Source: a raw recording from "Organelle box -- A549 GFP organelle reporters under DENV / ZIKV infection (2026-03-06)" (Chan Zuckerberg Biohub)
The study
Live A549 human lung adenocarcinoma cells, each well carrying one GFP-tagged organelle marker, are imaged in 3D every 6 h under dengue virus, Zika virus or no infection (two uninfected wells).

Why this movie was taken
It is one field of many in a survey of organelles under infection, not chosen for what it shows. It comes from the dengue well C2 (9 fields with this marker; fields may overlap and are not independent replicates). Left panel: GFP-tagged TOMM70, a mitochondrial outer membrane marker, as a maximum projection that may not span the whole cell depth, reduced in size, gamma 0.7, fixed contrast; the brightest parts can saturate. Right panel: label-free phase reconstructed from brightfield, one plane, same field. 0.353 µm per pixel; spinning-disk confocal. Only 4 frames, at 0, 6, 12 and 18 h after the first; filming began a few hours after virus was added (exact time and dose not given). No channel reports which cells are infected. Cells can move, divide or detach unseen between frames. No correction for bleaching, drift or focus.

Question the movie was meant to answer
Do the distribution, shape or brightness of TOMM70-labelled mitochondria, or the cells' number and appearance, change over 18 h in the dengue well, and how does this compare with the Zika and uninfected wells?

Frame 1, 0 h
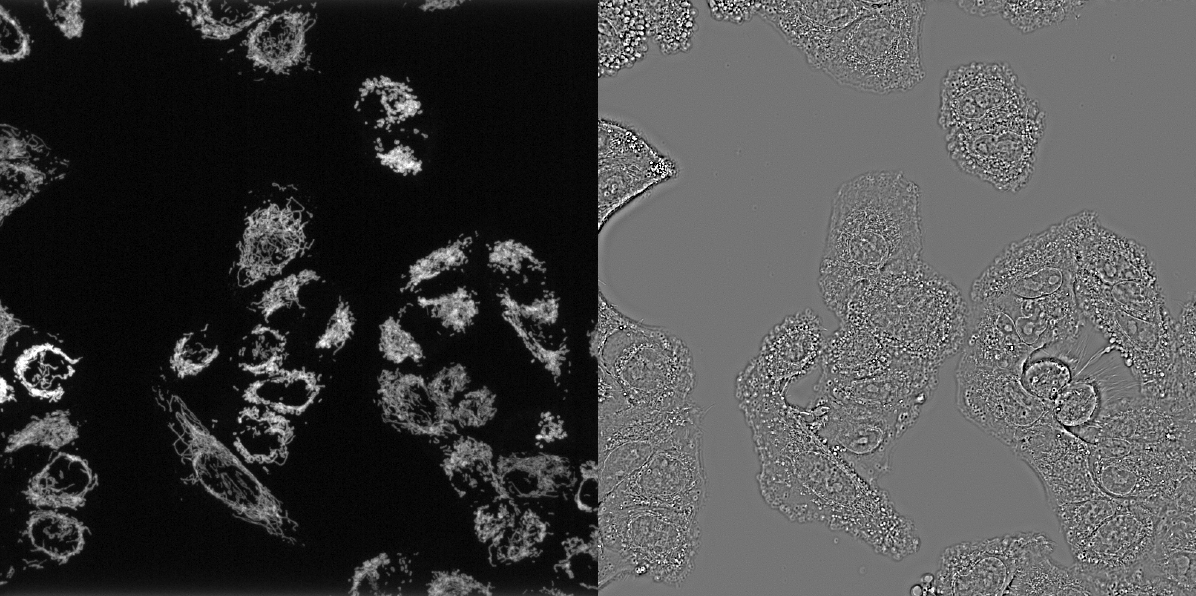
These A549 lung epithelial cells depend on mitochondria that constantly fuse, divide and travel along microtubules, and TOMM70-GFP outlines that network from its outer membrane. TOMM70 is an import receptor that takes precursor proteins from cytosolic chaperones. In other work it also helps the antiviral adaptor MAVS relay RNA sensing toward interferon. Dengue replicates on ER membranes, which contact mitochondria, and published studies report both elongation through reduced DRP1 activity and damage to the fusion machinery. The survey asks whether such remodelling, or cell loss, appears here.

At this first time point, already hours after virus was added, most cells are spread and attached in small islands, with tubular mitochondria packed around the nucleus. Network state varies: a spindle-shaped cell carries long filaments aligned with its axis, one cell at the edge of an island has a dense, bright perinuclear ring, and an isolated pair holds short, clumped mitochondria in granular cytoplasm. Two touching round cells, still tethered by retraction fibres, are probably daughters finishing division, so at least some cells are cycling.

This diversity could reflect cell cycle, shape, stress or marker expression. With no infection reporter, none of it can yet be assigned to dengue, and this frame is not an uninfected baseline.

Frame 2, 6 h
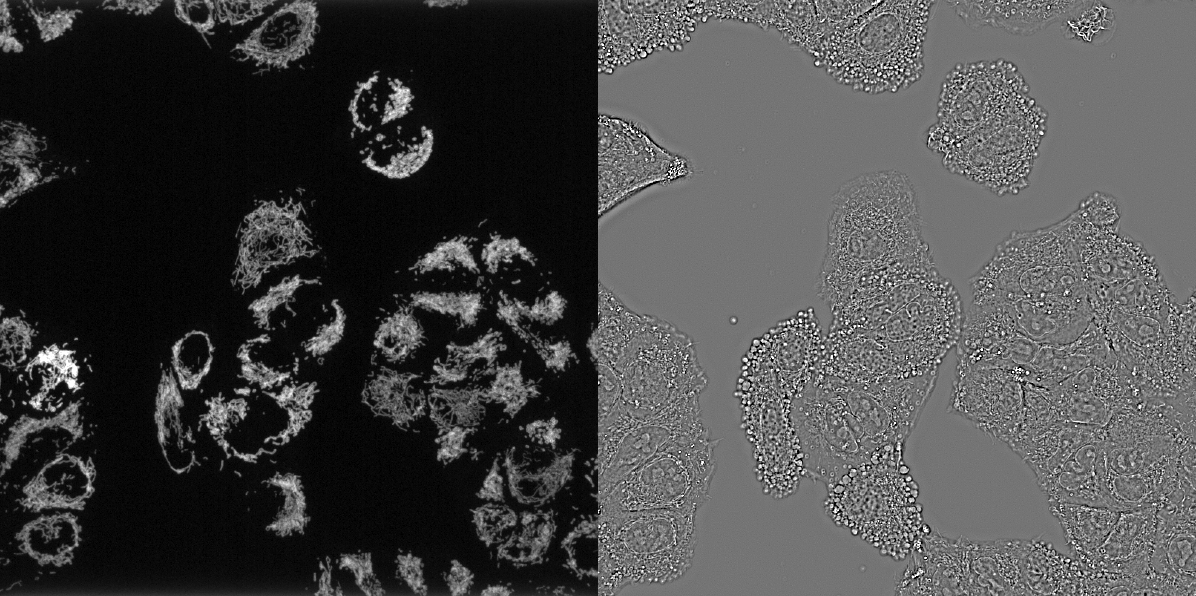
The cells stay attached and motile, but some at island edges have contracted and their mitochondria have regrouped. The two round cells have flattened into their island, and TOMM70-labelled tubules have spread out where their compact clusters lay, which supports the reading that they were finishing division.

Beside the central island, the long spindle cell's spread outline is gone. A narrow, heavily beaded strip there holds two nuclei, one ringed by mitochondria and one flanked by a bundle of long filaments. These are probably the small neighbour seen at 0 h and the spindle cell itself, contracted but with its filaments intact. A second beaded cell below them carries a crescent. Retraction, movement or division could explain this, and six-hour gaps prevent tracing identities. The beading may be blebs or vesicles, possibly a sign of stress; the isolated pair and cells at the field's corner already had it at 0 h.

Inside the central island, one broad mitochondrial ring encloses two closely pressed nuclei, so it probably belongs to two adjoining cells. In the isolated pair, also more beaded, short mitochondria have shifted from clumps into broken arcs. The bright perinuclear ring has become an irregular mass, though saturation may hide its structure.

Many neighbours keep tubular networks, so the response is patchy rather than field-wide. Unequal dengue infection could cause that, but so could ordinary stress; the uninfected wells must decide.

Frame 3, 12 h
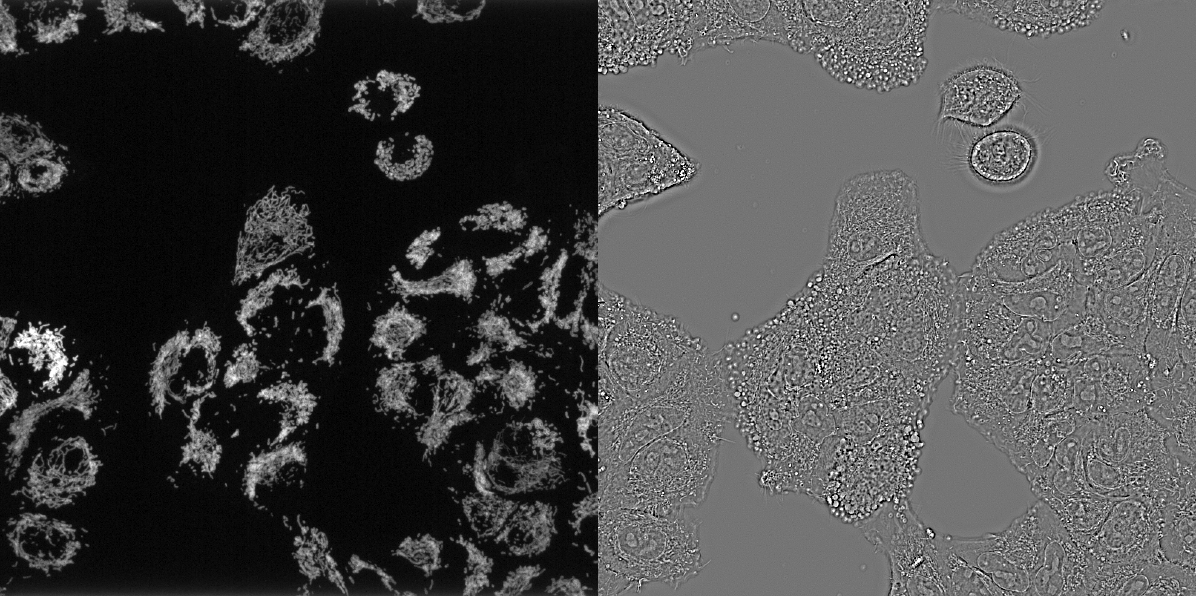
The cells are spreading into the gaps between islands, and the central island's mitochondria are redistributing as its nuclei move apart. The broad ring of tubules at 6 h enclosed two nuclei pressed together; those nuclei have separated and clumps of short rods now lie beside them, so much of the ring's break-up reflects cell rearrangement rather than one network fragmenting. Detached pieces in this island have still roughly doubled, from about 35 to 66, with loose fragments in the surrounding cytoplasm, so some added fission or reduced fusion is possible. The neighbouring trapezoid-shaped cell keeps long filaments, which argues against blur alone and keeps the response patchy.

The contracted strip at the island's left edge has respread against its neighbours, and its ring and filament bundle have drawn together into one basket. Contraction there was therefore probably reversible, so my stress reading of the beading is weaker as a sign of decline. The lower cell remains heavily beaded. The central island now touches the left island and is broadly joined to the right one; cells cover about 71% of the field, against 59% at 0 h.

In the isolated pair, one cell has become fully round and the other has pulled in to an angular shape; both trail retraction fibres and hold short mitochondria in partial rings. Mitotic entry or weakening adhesion could explain this, and neither is proof of infection. TOMM70 signal persists, with no field-wide dimming or cell loss.

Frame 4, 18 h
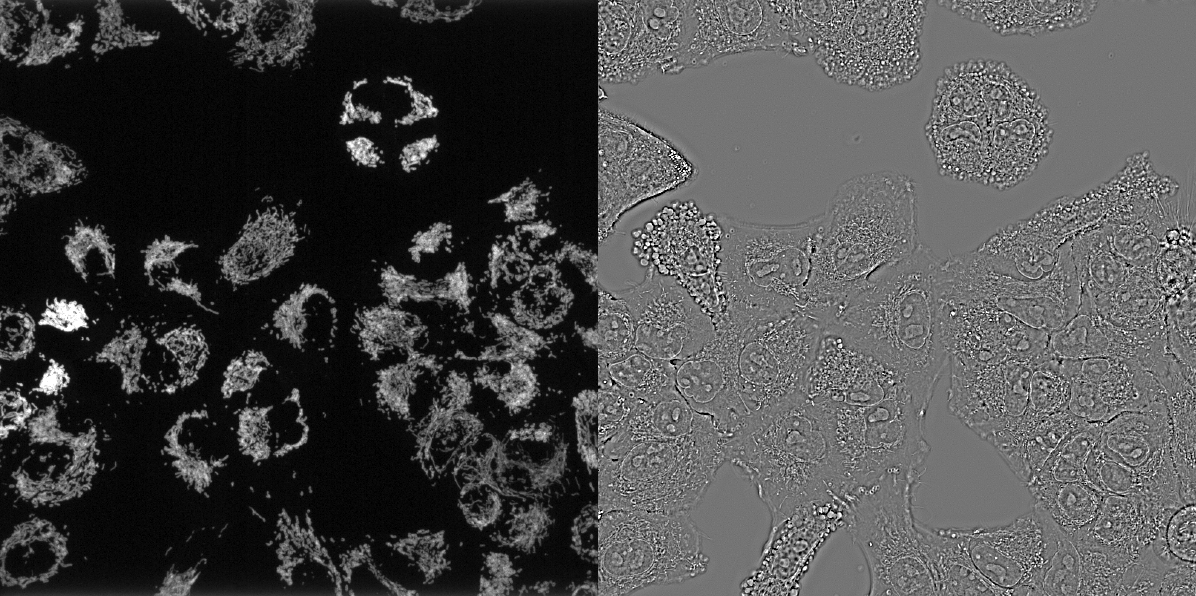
Cell division now explains much of the change. Where the isolated pair had pulled in, there is a compact, attached colony with four nuclei, each with its own TOMM70-labelled cluster, so both cells most likely divided. That favours mitotic rounding over the weakening adhesion I raised at 12 h. The very bright mitochondrial mass beside one nucleus has been replaced by two saturating masses, each capping its own nucleus. They are probably daughters that inherited the high marker level, unevenly, since one holds at least 1.8 times the signal of the other. Another very bright cell lay at the field's edge at 0 h, so re-entry of a neighbour is also possible.

The central and left islands have merged, and mitochondria there now form crescents and baskets around individual, well-spread nuclei. The pieces within them remain short, with about as many detached as at 12 h, so spreading has reorganised these mitochondria without visibly rebuilding long tubules. The central island's beaded margin has largely smoothed. The cell at its tip, if it is the same one, now holds shorter, denser tubules.

Heavily beaded cells now sit in the former gap above the left island and at the lower edge, so beading remains patchy. Rounded cells have appeared at the right edge, one smooth and possibly entering division, one rough and possibly dying; both are cut off by the field boundary. TOMM70 shows no field-wide dimming or collapse, and cells now cover about 80% of the field. Attributing any of this to dengue needs the Zika and uninfected wells.

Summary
A549 mitochondria form a network that fission, fusion and microtubule transport reshape with cell shape and the cell cycle. TOMM70-GFP outlines its outer membrane. At 0 h most cells are spread, with perinuclear tubules, while an isolated pair holds short, clumped mitochondria and another pair appears to be finishing division. By 6 h those round cells have flattened, some edge cells are contracted and beaded, and the spindle cell has probably shrunk around a bundle of its filaments. At 12 h two nuclei that shared a mitochondrial ring have moved apart, leaving separate clumps and more detached pieces; a neighbour keeps long filaments, and the isolated pair has pulled in. By 18 h that pair has become a colony of four nuclei, most likely through two divisions, and the islands have joined. Clumps now surround individual nuclei as crescents and baskets, so rearrangement and division explain much of the apparent fragmentation, though pieces in the central island stay short. The population kept attaching, moving and probably proliferating, despite patchy beading.

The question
Partly answered. Mitochondrial distribution and shape change in individual cells at every interval, but this dengue field does not depart clearly from uninfected ones. Small detached pieces make up 10% of the mitochondrial outline at 0 h and 12% at 18 h here, a steady 11% in a second dengue field, and 9–11% then 11% in three uninfected fields from two wells. In one Zika field the same measure rises from 12% to 17%, where tubules visibly give way to rods and dots. TOMM70 signal per cell area is steady here (down 3%), within the range of the other fields (down 10% to up 15%); saturation and projection depth limit that. Cell-covered area grows 1.36-fold here and 1.34- to 1.40-fold in the other five fields, infected or not, so no cell loss is evident. Beading and rounding also occur in uninfected fields. With one well per virus, few fields, no infection reporter and unknown dose, this neither shows nor excludes a dengue effect, and a few infected cells could be hidden in the average. Published impairment of fusion in dengue-infected A549 cells was seen at 24 h and at high dose [PMC4696832], so timing may matter.

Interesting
1. The isolated pair carried short mitochondria at 0 and 6 h, well before one cell rounded at 12 h, and its descendants remain compactly clustered. Mitotic fission alone probably does not explain this; a shared lineage state or infection could. Moderate confidence in the pattern, low in the cause. Test: minute-scale imaging, then dengue NS3 or dsRNA staining of the same cells.

2. Very high TOMM70 signal marks one cell fully in view through 12 h, plus another at the field's edge at 0 h, and two adjacent cells at 18 h, one with at least 1.8 times the signal of the other. Heritable expression with uneven partitioning would fit; so would re-entry of the edge cell. Low to moderate confidence, since the division was unseen. Excess tagged TOMM70 might itself alter mitochondria. Test: lineage tracking, then sort bright and dim cells and compare mitochondrial shape and interferon responses.

3. Heavy beading seems reversible and not specific to infection: the central island's margin smooths by 18 h, and an uninfected island contracts, beads and respreads over 12 h. It could be blebbing, vesicles or lipid droplets, during retraction or stress. Moderate confidence in reversibility, low in its nature. Test: membrane and lipid-droplet dyes with a caspase reporter, in infected and uninfected wells.

